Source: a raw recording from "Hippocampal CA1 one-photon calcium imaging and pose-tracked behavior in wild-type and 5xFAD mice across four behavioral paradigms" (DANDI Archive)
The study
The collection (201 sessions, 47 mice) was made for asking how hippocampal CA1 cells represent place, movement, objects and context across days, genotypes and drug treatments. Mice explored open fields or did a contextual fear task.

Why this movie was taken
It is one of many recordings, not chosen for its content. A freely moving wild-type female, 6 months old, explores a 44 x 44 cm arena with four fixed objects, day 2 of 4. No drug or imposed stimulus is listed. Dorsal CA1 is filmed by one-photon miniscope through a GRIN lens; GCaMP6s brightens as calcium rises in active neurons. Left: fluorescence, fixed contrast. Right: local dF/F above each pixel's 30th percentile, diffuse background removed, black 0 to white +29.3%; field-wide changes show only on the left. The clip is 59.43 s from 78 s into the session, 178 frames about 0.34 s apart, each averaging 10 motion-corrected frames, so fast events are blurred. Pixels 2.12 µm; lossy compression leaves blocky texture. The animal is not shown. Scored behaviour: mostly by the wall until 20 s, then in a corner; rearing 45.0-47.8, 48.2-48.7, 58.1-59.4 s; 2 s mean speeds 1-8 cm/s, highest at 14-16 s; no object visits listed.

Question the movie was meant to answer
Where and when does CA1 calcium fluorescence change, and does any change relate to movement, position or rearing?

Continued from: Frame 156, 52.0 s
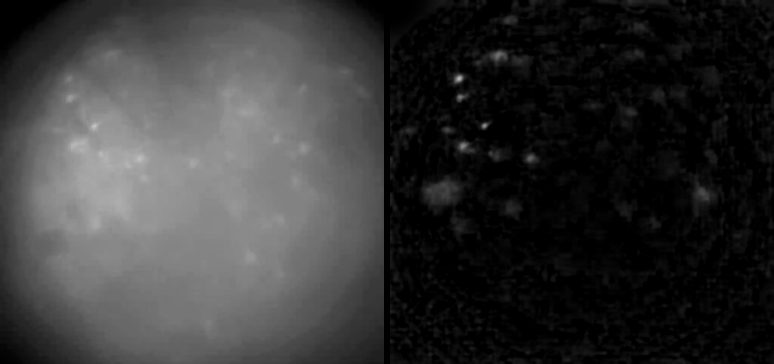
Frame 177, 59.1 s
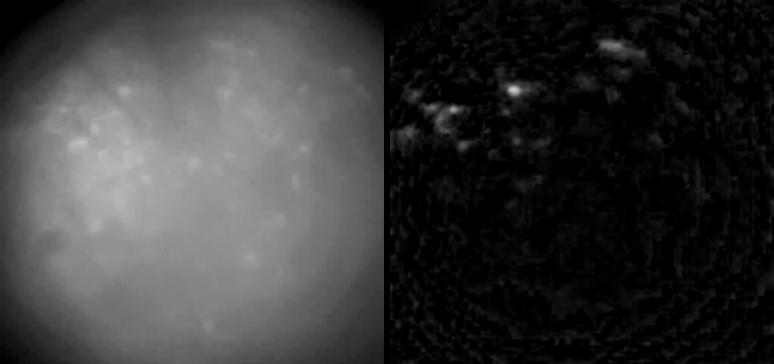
CA1 hands activity from a chain of small sources to a cluster at the nearby lens edge, then to one new cell during the last rear. The chain mostly fades by 55.7 s, although one soma persists weakly. The cluster emerges by 54.4 s, is bright by 55.7 s with two closely packed cores, and weakens by 59.1 s, suggesting bursts in neighbouring cells over several seconds. Its onset precedes the rear at 58.1 s, so rearing cannot have started it. Across the field, another source brightens by 55.1–55.7 s and is nearly gone by 59.1 s.

A compact cell on the mid-field side of the cluster is silent until the rear begins at 58.1 s, appears at 58.4 s and is bright by 59.1 s in both views, fitting a fresh burst. The timing invites a link to rearing, but the same spot stayed silent through the rears at 45–49 s, so rearing is not sufficient to make it fire. The cluster also breaks into a curve and a far source elongates; whole-field movement is under 1 µm here, so sideways motion is unlikely to explain the new cell, though focus could alter the softer shapes. Across the clip, CA1 keeps a sparse set in which several cells return more than once; neither rearing nor corner occupancy alone explains their timing.

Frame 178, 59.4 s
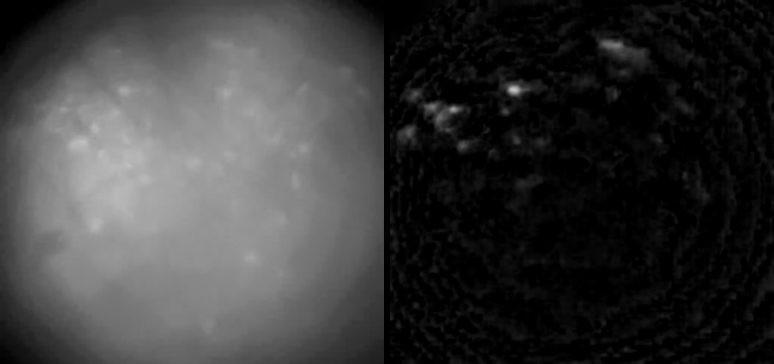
CA1 barely changes in this last third of a second, about 1.3 s into the rear: the same few cells stay active and no new one clearly joins. The compact cell that had just switched on keeps its place and nearly all its brightness in dF/F. It is therefore unlikely to be a one-frame movement artefact, although the interval is too short to tell continued firing from slow GCaMP6s clearance.

The lens-edge cluster also persists, its curved part slightly fuller, so its decline has at least paused. The curve may be closely packed cells or processes. The sources hold their positions, so sideways tissue movement is small here, but the far elongated source becomes more diffuse at one end, and a small focus change could explain that. The clip ends mid-rear, so whether this activity would stop with rearing stays unknown.

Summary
Dorsal CA1 keeps most of its pyramidal cells quiet while a small, changing set fires. GCaMP6s reports that firing as calcium signals that outlast the spikes. Two neighbouring sources near the lens edge stayed active while the mouse was nearly still, from 0 s to about 8 s; both then faded, the stronger to a remnant by 13.4 s, when a neighbouring group and mid-field cells were active. Diffuse raw fluorescence rose across the whole field from about 8 s, dipped at 12–13.4 s, and peaked about 45% above its earlier level at 16.8–17.8 s. It fell slowly, and was still nearly 10% up at 23.5 s. It probably carries neuropil and out-of-focus signals. A compact soma emerged by 16.8 s, dominated through the move into the corner at 20 s, and faded slowly to a remnant by 30.9 s. A nearby cell fired at 9.4 s and again around 24–28 s and 33–36 s. These same two spots led again at 41–49 s and declined by 52 s, so the active set partly recycles its members. A lens-edge cluster was bright by 55.7 s, and a new cell came on at 58.4 s, during the last rear.

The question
The movie answers this partly. It shows clearly where and when fluorescence changed: in discrete cells, almost all in one half of the field, taking turns and often returning. The best behavioural link is between the shared raw signal and movement. It rose as mean speed went from 1 to 3 cm/s, peaked within 2 s of the fastest running (14–16 s), and correlated with speed over the minute (r about 0.6). Five clips from other mice of the same collection gave positive values too (about 0.5–0.8), each above every time-shifted comparison. This does not say whether neurons, blood flow or tissue movement carry it. Single cells fit behaviour less well. The strongest soma spanned corner entry and cells kept turning over in the corner. One cell fired by the wall at 12–20 s and again in a corner during and after the 45 s rear. Two leading cells were active before that rear. The cell at 58.4 s switched on just after the last rear began, but was silent in earlier rears. With three corner visits, corners unnamed, and few rears, no coding claim is possible.

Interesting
1. One soma stayed active for about 14 s (16.8–30.9 s), declined with a halving time of about 4 s, and its spot fired again at 43.6–49 s. Sustained firing is likely, since one transient should clear sooner; the display ceiling hides its true peak. It could be a place cell, a state-driven cell or an interneuron. Matching it across the whole session to position, heading and speed, with spike inference or cell-type labelling, would help.

2. Active sources often lay close together and seemed to take over from one another, as at 24–26 s and 50–52 s. Across the 60 strongest sources, however, pairs within 60 µm were no more correlated, positively or negatively, than time-shifted traces, so this clip gives no support for local coupling. Two-photon recordings in freely moving mice likewise found no clustering of place fields among neighbouring CA1 cells [PMC12933062]. One minute is too short to exclude a weak effect; whole sessions with source separation would test it.

3. Half the field stayed nearly silent in dF/F, although raw images show somata there in focus and the shared rise was as large there. Missing indicator or missing light is therefore unlikely as a full explanation. A steady indicator signal in unhealthy or filled cells, or truly quiet cells, remain possible. Imaging other sessions and mapping expression in histology would separate these.

